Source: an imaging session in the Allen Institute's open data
# Different layer 6 feedback cells favour a lone patch and a moving field

A small patch of moving dots and a whole screen of them raised the average fluorescence of this mouse's layer 6 neurons by the same amount, about 9%. But they favoured different cells, at the two ends of a continuum. One set answered the lone patch with a burst and cared little which way it moved. Another barely responded to the patch and, along with many intermediate cells, gave a steady, precise report of the direction of the whole field. Both sets were swept by a rhythm of three to four beats a second, which came and went over minutes. While it was present, the response to a wide field often stalled if another wide field had just been shown.

## The cells and the experiment

Corticothalamic neurons in layer 6 of primary visual cortex send axons back to the thalamus that feeds the cortex. Other work shows that they excite thalamic relay cells directly and inhibit them through the reticular nucleus, and that their feedback sharpens the thalamus's preference for small stimuli (Born et al., 2021). They also recruit interneurons that turn down the cortical column above them (Olsen et al., 2012; Bortone et al., 2014). Recorded singly in anaesthetised mice, they fire very sparsely and are sharply tuned (Vélez-Fort et al., 2014).

Here the Ntsr1-Cre line put the calcium indicator jGCaMP8s into these cells in a seven-month-old male mouse. Two-photon imaging followed 449 cell bodies at nominal depths of 403, 433 and 461 µm for 69 minutes. That is shallow for layer 6, so their identity rests on the genetic label. Three more planes, 19 to 69 µm deep, caught 98 small profiles, presumably dendrites, in layer 1.

The mouse watched small gratings that mapped receptive fields, full-screen drifting gratings, and two minutes each of grey and black screen. Then came 2,024 one-second showings of moving dots, half a second apart. The dots filled a wide field, or a patch about an eighth as wide, or both with different directions. The patch appeared alone on a fifth of trials and probably sat at the screen centre. Faint stray light from the screen suggests bright dots on a dark ground. Times come from the display itself, because the listed stimulus times ran one second late.

Responses are percentage changes in fluorescence from the blank-screen level. Most cells (79%) responded to the position of the small gratings. Well-defined receptive fields were about 22° across and lay about 12° above the screen centre. No running or pupil record was available. The measurements come from one session in one mouse, and the mechanisms offered for them are untested.

## A patch and a wide field recruit different cells

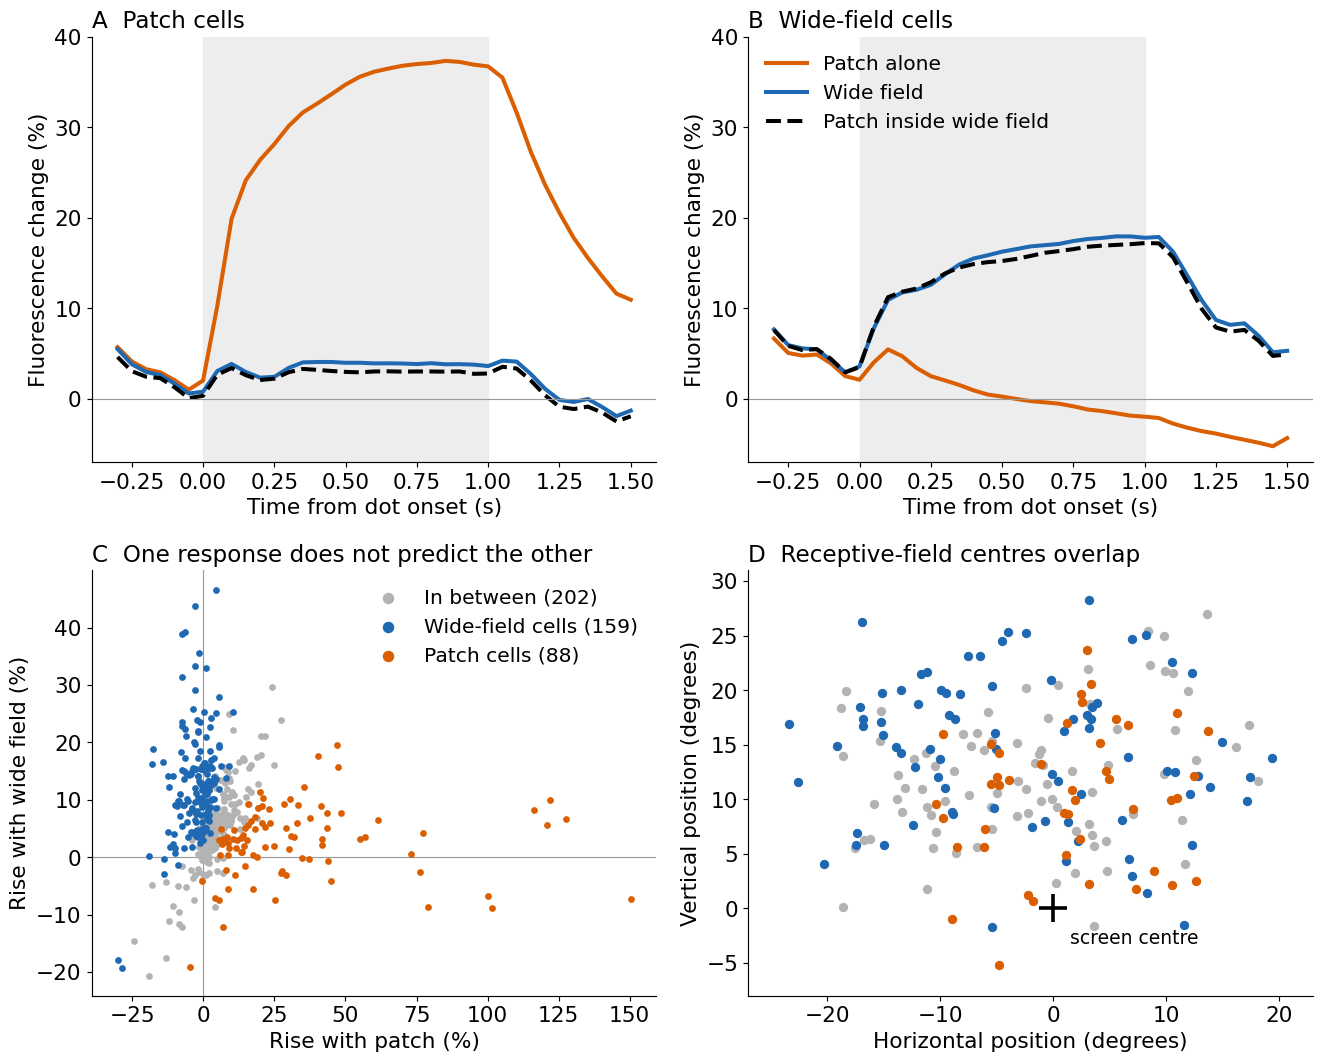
Of the 449 cells, 88 (20%) clearly preferred the patch and 159 (35%) the wide field, meaning that their two responses differed by more than half the trial-to-trial spread. On trials not used to sort them, patch cells rose by 34% to the patch and by 4% to the wide field (A). Even their best wide-field direction gave only 13%. Surrounding the patch with dots cut the response to 3%, although the patch was still there. Wide-field cells did the reverse, with no sustained response to the patch and 16% to the field (B).

A cell's response to one stimulus said little about its response to the other. The correlation was −0.07 for rises from the level just before each stimulus (C), and 0.26 for changes from the blank screen. Preference was stable, correlating at 0.92 between the first and second halves of the dot trials. Subtracting the whole glow of the surrounding tissue lowered the average response to about 3% for either stimulus but left the preferences intact. Still, the two sets are the ends of a continuum, with 202 cells in between. They were mingled at all three depths, and nearest neighbours were no more alike than chance.

Receptive-field position explains a part (D). Among cells looking within 10° of the screen centre, patch cells outnumbered wide-field cells 13 to 9. Beyond 20° they were outnumbered 35 to 5. Yet position predicted only about a tenth of the variation in preference, and cells looking at nearly the same spot often made opposite choices.

The obvious mechanism is surround suppression, strong in some cells and weak in others. Two results qualify this. Patch cells responded well to a full-screen grating of their preferred direction (45%), so size alone does not silence them. They also responded as much to a patch of incoherent dots (37%) as to coherent ones (35%). My guess is that they report a bright object against an empty dark ground, a contrast that disappears when dots cover the screen, although size and total light were not varied separately.

## A patch moving against the field does not stand out

A circuit built to find moving objects should respond more when the patch runs against its background. This population did not. With fully coherent dots, its mean response was 9.0% to uniform motion and 9.0% with the patch moving the opposite way. With less coherent dots the conflict lowered it by about one point. The 38 cells looking nearest the screen centre also responded slightly less to the conflict, 13% against 14%. Only 4% of all cells responded reliably more to it, and 12% less.

The cells did see the embedded patch, since its direction affected 36% of them. They appeared to pool it with the surrounding motion. The patch supplied about a third of the directional drive in cells looking within 10° of the centre, and 12% in cells looking more than 20° away. Simple summation over the receptive field would give this pattern. Because the patch probably covered only the lower part of most receptive fields, a better-centred one might still reveal sensitivity to motion contrast.

## The same cell signals an axis for gratings and a direction for dots

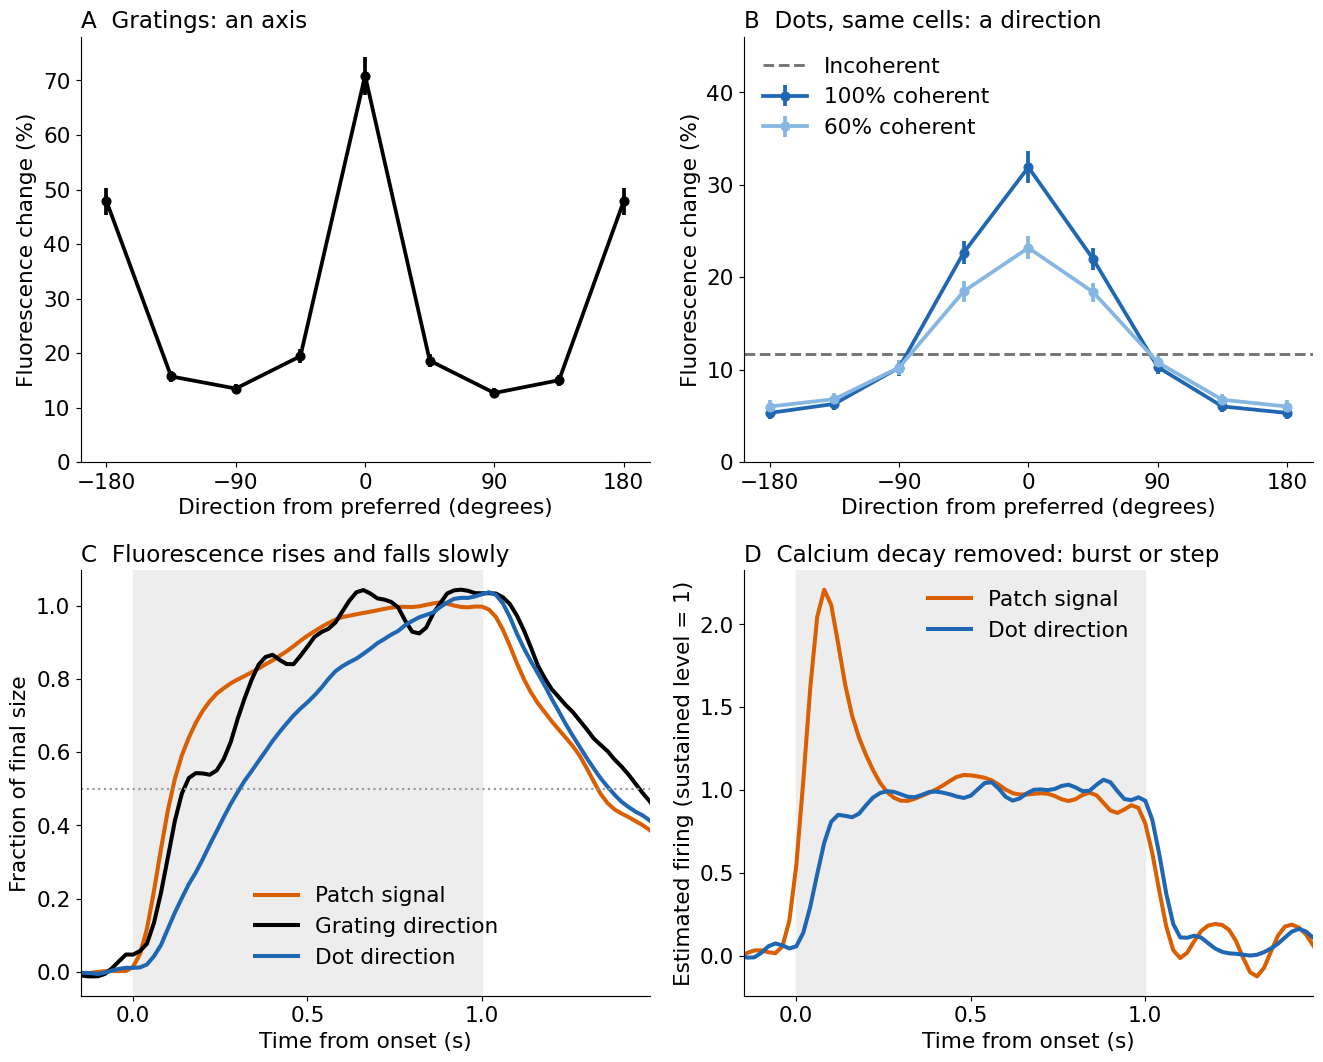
For a cell class known for near silence, participation was high, although imaging may overlook silent cells: 71% were tuned to the gratings and 67% to the direction of wide-field dots. The roughly 250 cells tuned to both behaved very differently in the two cases.

With gratings they were sharply tuned to an axis (A). They rose by about 70% to the preferred direction and 47% to its opposite, but by less than 20% just 45° away. With dots they had one broad peak (B), rising by 32% to the preferred direction and under 6% to the opposite. On a scale where 0 means equal responses to opposite directions and 1 means a response to only one, the median cell scored 0.19 for gratings and 0.70 for dots. Saturation of the indicator is an unlikely cause, because 56 cells with similar peak responses to both stimuli showed the same gap (0.19 and 0.65). The slight bias seen with gratings pointed within 45° of the preferred dot direction in 77% of cells.

Incoherent dots gave an intermediate response of 12%, so coherent motion pushed a cell up in one direction and down in the other. When 60% of the dots moved together the peak was 23%, close to the 24% expected if the effect grows in proportion to coherence. The population identified which of eight fully coherent directions was showing on 96% of single trials. For the lone patch it managed 49%. Field direction was not the preserve of wide-field cells: the intermediate cells reported it about as well, and over half the patch cells were tuned to it.

One possible mechanism has two parts. Orientation-tuned input would dominate when a grating matches it. Dots contain all orientations and drive that input weakly, leaving a directional imbalance of excitation and inhibition to decide the response. The stimuli also differed in background brightness and perhaps in speed, which could contribute. In this mouse, gratings alone would have understated how directional the feedback can be. Under anaesthesia, by contrast, corticothalamic cells mostly fire to just one grating direction (Vélez-Fort et al., 2014).

## The patch evokes a burst and dot direction a steady signal

In fluorescence, the patch cells' preference for the patch reached half its final size 0.11 s after onset (C in the figure above). The difference between opposite grating directions took roughly 0.14 s, an uncertain figure from only ten repeats. The difference between opposite dot directions, in the same cells, took 0.31 s and was still growing near the end of the second.

Most of that slow climb reflects accumulating calcium. The dot signal took about as long to fall by half after the dots vanished, 0.35 s, and steady firing would produce just such a rise and fall. With the decay removed, the estimated directional firing passed half its sustained level within about 0.1 s, was nearly complete by 0.2 s, and then stayed flat (D). Between 0.1 and 0.2 s the population already identified one of four fully coherent directions on 63% of trials.

The patch signal began only about 0.06 s earlier, roughly one imaging frame. It looked much faster because it opened with a burst, estimated at about twice its sustained level. The grating signal also opened with a burst, and the wide-field cells' overall response to the field was prompt too, reaching half size in about 0.1 s. A plausible reason is that the sudden appearance of a pattern drives cells at once, whereas dots must travel some distance before they have a direction.

Cells also kept a repeatable order. Among 147 strongly directional cells, the middle 80% reached half their final fluorescence between 0.16 and 0.43 s, and their ranks correlated at 0.54 between separate sets of trials. Depth made no difference. On some trials direction really did arrive late, along with the rhythm described next.

## The layer switches between a rhythmic and a smooth state

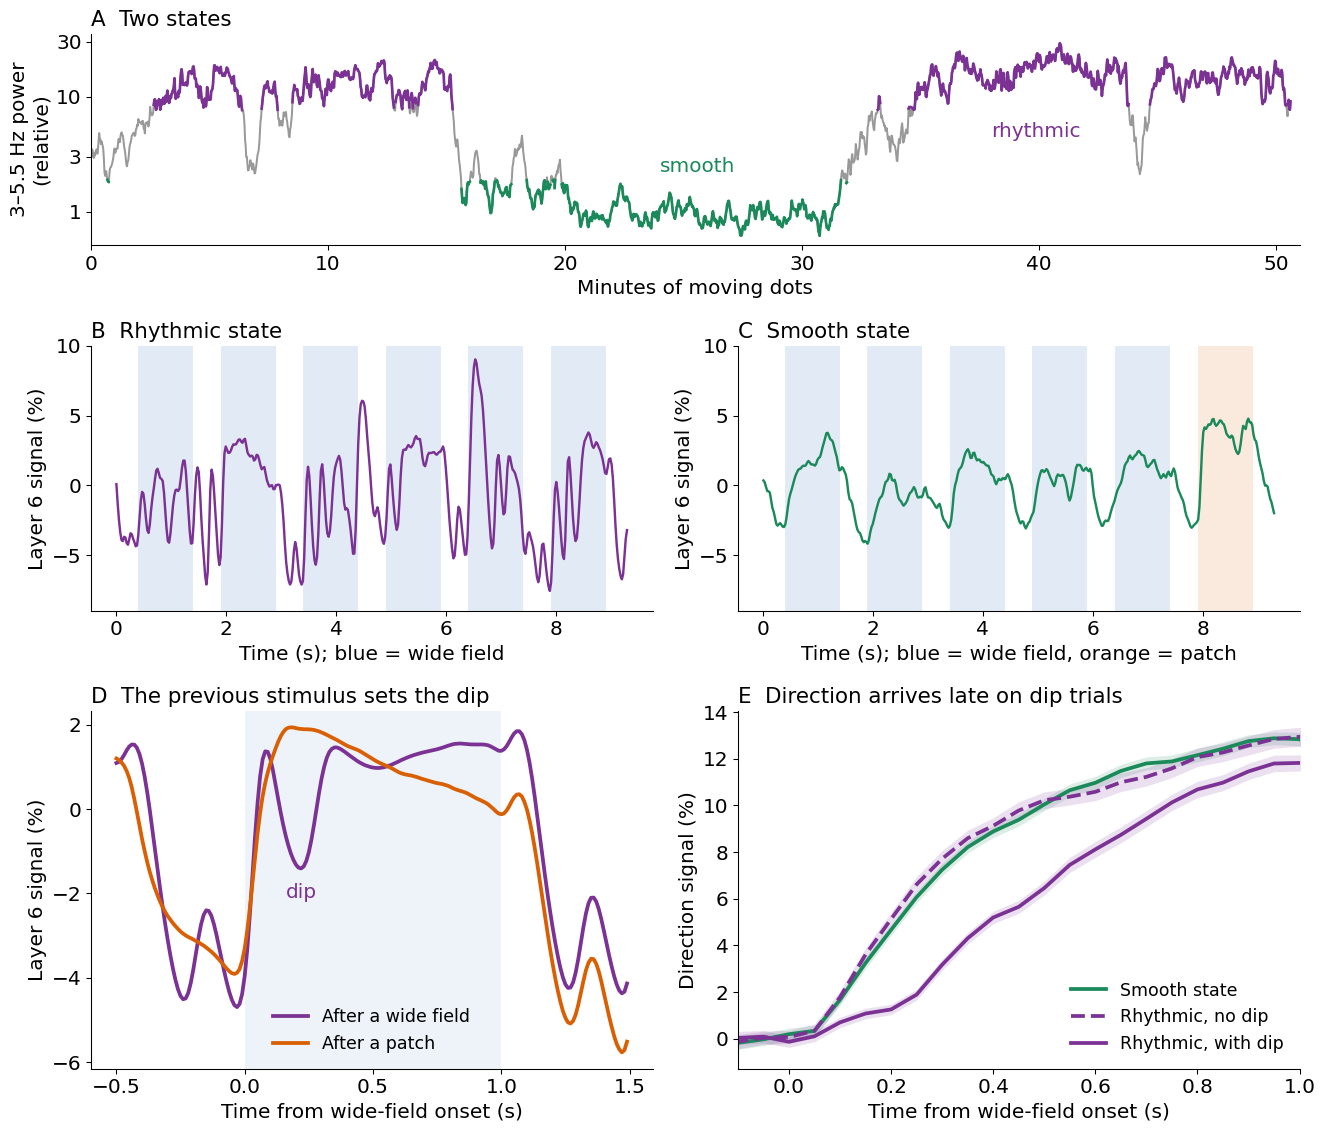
For 52% of the dot trials the layer was in a rhythmic state, and for 29% in a smooth one, with the rest intermediate (A). Power at 3–5.5 Hz in the pooled glow of the labelled tissue differed about sixteenfold between them. The rhythm held for most of the first quarter of an hour of dots, faded, stayed away for one unbroken stretch of 12 minutes, and returned. Steady drift or fatigue cannot produce that sequence.

The rhythm came in short runs with beats about 0.28 s apart (B, against C), and brief runs also occurred on the blank screen. Patch cells and wide-field cells rose and fell in phase. Most cell bodies (84%) oscillated more than the tissue around them, but typically by only a tenth, so the rhythm is best read as a property of the population. The disappearance of the wide field was a good trigger. In the rhythmic state a rebound, peaking about 0.36 s after the dots vanished, followed 58% of wide fields but only 23% of patches. This dependence on what was shown argues against a heartbeat or movement artefact.

Cells kept their preference for patch or field across the states (correlation 0.86), but the balance shifted. In the smooth state the patch signal was about a fifth smaller and the direction signal slightly larger.

A 3–5 Hz oscillation that reduces visual responsiveness is known in mouse visual cortex (Einstein et al., 2017). A loop in which thalamic cells are inhibited and then rebound together is a plausible source, and the cells recorded here would form the descending limb of that loop. The smooth state may be arousal or running. A narrow 11 Hz ripple, probably a fast and regular pulse, stood out during it. That reading remains a guess, and Einstein and colleagues found their rhythm at both high and low arousal.

## One wide field primes the response to the next to stall

In the rhythmic state, the response to a wide field often started, collapsed to a trough at 0.22 s, and recovered by 0.35 s (D). This dip, counted when it was deeper than 99% of those in the smooth state, occurred on 57% of 676 trials that followed another wide field. It occurred on only 7% of 162 trials that followed a patch, and the contrast held in both rhythmic periods. Cell bodies gave 53% and 8%, or 30% and 3% with all the surrounding glow subtracted. Responses to a patch seldom stalled, even after a wide field (17%).

The dip came with a delay in the message (E). On dip trials the population's direction signal needed 0.45 s to reach half size. On rhythmic trials without a dip it needed 0.24 s, much like the 0.26 s of the smooth state. Taking all rhythmic trials, dip or not, it needed 0.36 s after a wide field and 0.26 s after a patch. Between 0.15 and 0.3 s, the population identified one of four directions on 80% of smooth-state trials and 62% of rhythmic ones. Given the whole second, it scored 99% and 97%. The rhythmic state therefore cost mainly time.

Ordinary adaptation to direction was slight. When a cell's preferred direction had just been shown, the gap between its responses to opposite directions late in the next trial changed by −3% (95% interval −10% to +7%).

One explanation for the stall is that the end of a wide field leaves the thalamocortical loop inhibited and ready to rebound. The next onset would then set off a synchronous burst followed by a pause. The dip is not simply the next beat of a running oscillation, because it still occurred on 49% of trials with no clear rebound beforehand, against 62% with one. A wide field also delivers far more light than a patch, so the memory could begin in the retina.

## Cells that like the same thing fluctuate together

Across repeats of a stimulus, pairs of patch cells varied together with a mean correlation of 0.08, and pairs of wide-field cells with 0.09. Mixed pairs reached only 0.03. Cells preferring the same direction were about twice as correlated as cells preferring opposite ones, 0.09 against 0.05. All these pairs were more than 40 µm apart. Subtracting all the surrounding glow lowered every value by about 0.03 but kept the gaps, so spilled light is an unlikely cause of the grouping. The rhythmic state doubled the average correlation, from 0.04 to 0.08.

In the four minutes of blank screen the grouping nearly vanished. Pairs within a set correlated at 0.062 to 0.063 and mixed pairs at 0.058, a gap that exceeded chance but was tiny. The sets thus look less like self-sustaining assemblies than like cells that share visual input. Chance differences in the dot pattern, or in eye position, could supply some of that shared variation.

## Some of these cells appear to reach layer 1

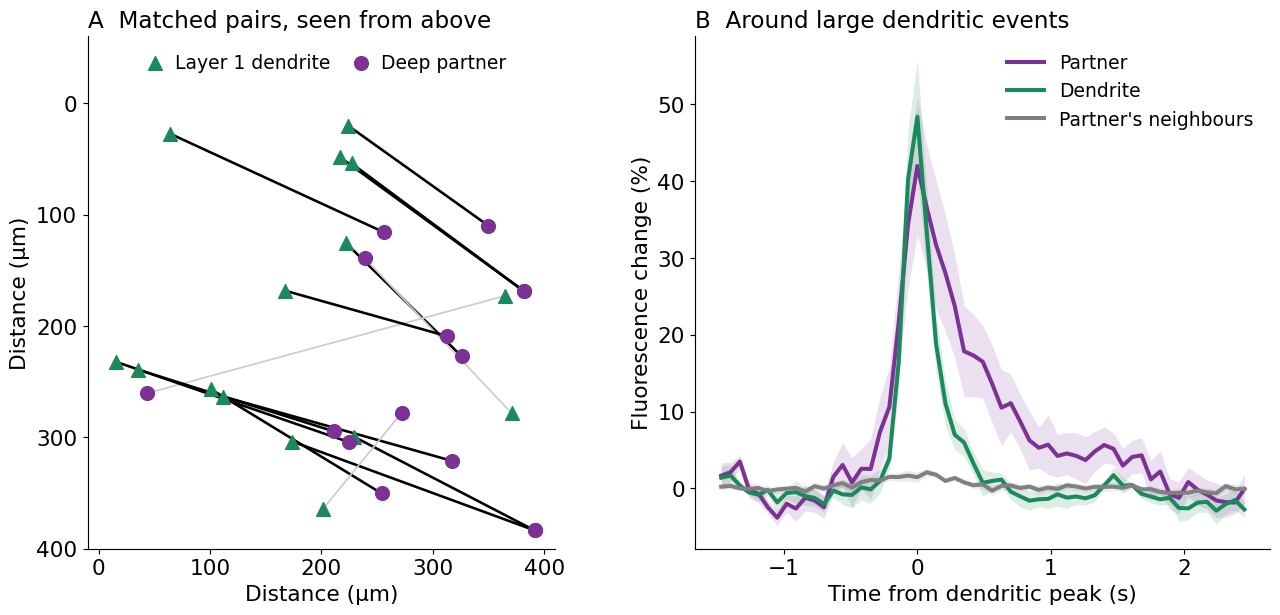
Corticothalamic dendrites are usually described as ending in the middle layers, although a type extending towards layer 1 is known, for example in monkeys (Rockland, 2021). Layer 1 here was full of labelled branches. Fifteen of the 98 superficial profiles had the same best-correlated deep partner in both halves of the session. Twelve of these pairs, involving ten partners, were displaced in the same direction by about 190 µm (A). Random pairing never lined up as many in 5,000 tries. Light leaking between planes would have produced no displacement.

The parallel lines suggest a column of dendrites leaning relative to the microscope, and the fibres visible among the cell bodies ran along the same axis. Receptive fields agree. Those of 14 well-mapped superficial profiles were shifted by about 9° from those of the cells directly beneath, in the direction and by the amount the lean predicts.

At the 50 largest events in each of the twelve dendrites, the partner rose by 42% on average and its neighbours by less than 2% (B). Moment-to-moment coupling was much looser, with correlations of 0.05 to 0.30, partly because the dendritic signals were faint. Bursts of spikes probably travel up the roughly 400 µm of dendrite, although the recording cannot tell which end leads. No dendrite was traced, so each pairing is an inference.

## What the thalamus may receive

In this mouse, feedback cells in one small region of cortex carried at least two signals in overlapping populations: a burst and sustained response to a lone patch, and a steady report of which way the whole scene was moving. Both began within about a tenth of a second, though the rhythm could hold up the second. Activating or silencing the cell class as a whole would mix them. If patch cells and wide-field cells contact relay cells and reticular cells in different proportions, they could help the thalamus favour small stimuli over large ones. That is a guess, and testing it requires knowing where each set's axons end.

